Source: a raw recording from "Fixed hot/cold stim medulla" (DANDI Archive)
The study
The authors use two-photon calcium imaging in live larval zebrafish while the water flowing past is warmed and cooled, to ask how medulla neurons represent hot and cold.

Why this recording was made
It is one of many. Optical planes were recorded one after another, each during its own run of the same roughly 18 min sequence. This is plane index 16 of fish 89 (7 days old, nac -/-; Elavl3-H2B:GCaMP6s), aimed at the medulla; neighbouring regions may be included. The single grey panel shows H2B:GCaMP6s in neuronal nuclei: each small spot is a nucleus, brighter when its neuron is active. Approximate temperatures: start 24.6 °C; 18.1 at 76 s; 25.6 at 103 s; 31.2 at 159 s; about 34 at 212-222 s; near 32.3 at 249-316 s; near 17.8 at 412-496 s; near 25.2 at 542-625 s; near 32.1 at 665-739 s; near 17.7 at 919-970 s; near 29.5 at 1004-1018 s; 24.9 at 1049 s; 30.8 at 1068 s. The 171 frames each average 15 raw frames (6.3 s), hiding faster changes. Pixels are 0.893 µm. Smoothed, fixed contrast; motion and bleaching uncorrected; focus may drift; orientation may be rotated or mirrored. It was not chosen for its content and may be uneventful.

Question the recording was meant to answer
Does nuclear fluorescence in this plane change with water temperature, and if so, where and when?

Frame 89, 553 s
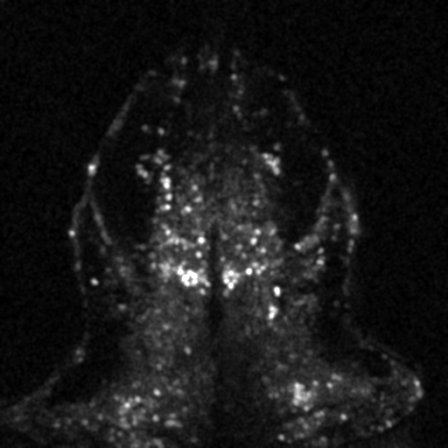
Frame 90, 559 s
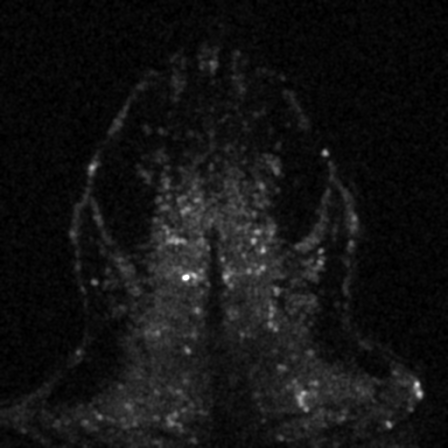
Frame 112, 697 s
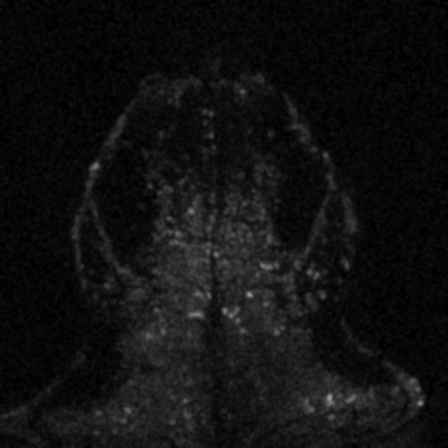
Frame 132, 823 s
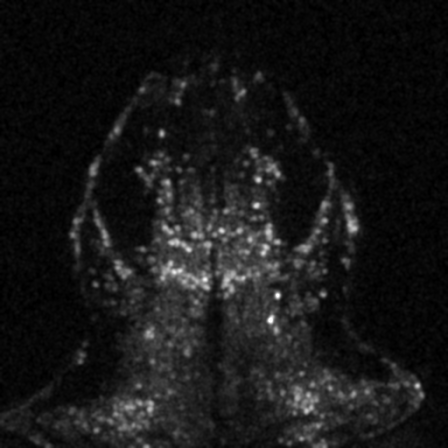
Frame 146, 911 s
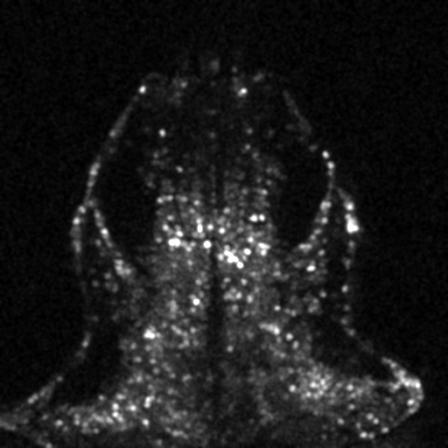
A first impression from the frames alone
The burst band appears to fill a zone that cold recruits only weakly, suggesting largely separate neuron populations. Seen: at 553, 823 and 993 s a near-symmetric curved band lights up. In cold frames with clear contrast (63, 496, 911, 974 s) much of this zone is dimmer than the cold-recruited clusters toward the narrow end and the paramedian nuclei toward the broad end. At 993 s the band is bright when the cold-recruited nuclei are nearly silent. Inference: sensory cold and movement-associated activity may occupy adjacent strips, perhaps segmental. The notes report the recurrence of the bands but not this complementary layout.

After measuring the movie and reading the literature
A burst band beside cold-active hindbrain neurons
In one plane of one larval zebrafish, a curved strip of hindbrain nuclei that flashes briefly three times responds less to cold than the nuclei on one side of it, but an unbiased test does not show that cold and flashes use separate sets of neurons.

The claim of separate neuron populations needs three tests: unbiased cell-wise overlap, a depth check, and a movement record. The first came out against it in this plane, the second passes for one of three bursts, and the third cannot be run.

What is seen: cold switches on the same nuclei in three of three coolings (rank correlation 0.80-0.86), and three brief events light a curved band, largely the same nuclei each time (0.61-0.69). The band lies directly beside dense cold clusters. Toward the narrow end the contrast is real: 4 of 22 band nuclei respond strongly to cold, against 26 of 45 (p=3e-4). It holds with nuclei chosen only in quiet frames (p=0.0015 raw, 0.03 after local background subtraction), but on a blind grid it holds only before subtraction (p=0.095 after). Toward the broad end the band is no dimmer at the cold peak (p=0.27), only later in the hold. The 'gap' is thus one-sided.

Separate cells? My first analysis found one nucleus strong in both against 7.5 expected. But those nuclei had been picked as peaks in either response, which manufactures a negative relation. With nuclei picked only from quiet frames, overlap is 10 of 37 against 8.8 by shuffle, and correlation is zero; for the 823 s event overlap is well above chance (18 against 7.5), and within the band cold and burst correlate positively. I withdraw the depletion. Quiet-frame picking may miss dark nuclei, so some separation remains possible.

In other movies the band recurs in none of four; fish 92 has a paramedian pair. Unbiased low overlap appears in three of four, or two of four on the grid, and plane 1 goes the other way; burst maps are poorly repeatable in three of these.

Could processing make it? Averaging 15 frames (6.3 s) could merge successive movements and blur nuclei; smoothing and the thick optical plane mix cold glow into band nuclei. Focus shifts at 553 and 993 s could silence cold nuclei, and it is telling that the well-focused 823 s event is the one in which cold nuclei join. The band itself is not a processing product: it sits in the same frame as the cold clusters and the strip texture matches the cold plane.

Untested: cause and segment. Events near 993-1000 s in five of six movies fall in fast warming, so they may be warming-evoked or movement. The nearest opened paper is PMC6134141, which separates swim and visual cells; only this band beside a cold cluster is left as new.

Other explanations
1. Detection bias (nuclei chosen from response maps) makes sets look disjoint. For: depletion disappears with quiet-frame and grid sampling. Likelihood for the main-plane cell-wise separation: about 0.7. It does not explain the narrow-end strip difference.
2. Depth change. For: 2-3 px drift and focus correlation 0.62-0.66 at frames 89 and 159; the only burst with good focus (823 s, 0.79) is the one where cold nuclei join in. That pairing makes depth a serious reason for silent cold nuclei at 553 and 993 s (about 0.4). Against: in frame 132 band and cold clusters are bright together, and strip texture around 823 s matches the cold hold at 0.77, about 0.2 at 4 px offset, so the band is in the cold plane.
3. Warming-evoked sensory activity instead of movement. For: an event near 993-1000 s, during fast warming, in 5 of 6 movies. Against: 823 s is near-constant temperature. About 0.3; warming-triggered movement also fits.
4. Separate motor and cold populations truly present but diluted by mixed pixels and quiet-frame detection. About 0.2.
5. Saturation/display: <=0.55% pixels saturated in cold frames, <=0.1% in bursts. Negligible.

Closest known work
Nearest: PMC6134141 (opened, passages): larval zebrafish hindbrain, swim-correlated and stimulus-correlated cells in different clusters and places, with a medial glycinergic stripe. Same: stimulus and motor hindbrain sets mapped by cell. Differs: visual motion, tail tracked, longitudinal stripe, no temperature. Left as new: only a brief transverse band next to, and less cold-driven than, a cold-rich cluster, in one plane of one fish.
PMC7618495 (opened, passages): segmentally identified reticulospinal neurons with modular recruitment; no cold.
PMC10545542 (opened, passages): V2a reticulospinal recruitment; stimulation can evoke struggles; no cold.
PMC10942351 (opened, passages): visual and behaviour-related activity, partly overlapping cells, whole brain.
PMC12393609 (opened, passages): motor- and non-motor-associated hindbrain groups; no cold.

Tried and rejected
Rejected: my depletion result of 1 vs 7.5 (p=0.001) and the a check overlaps, because of biased nucleus selection; redone in a check. Also against: of 18 background-subtracted threshold tests per the a check sweep (6 of them on averaged bursts or held cold) most were at chance; 823 s alone 5 vs 5.5 (p=0.52), 993 s alone 2 vs 5.0 (p=0.08). The band's AP profile could not be reproduced in plane 12 or fish 92. Cannot be run here: tail movement, atlas segment, z-stack depth, and raw 2.4 Hz timing.

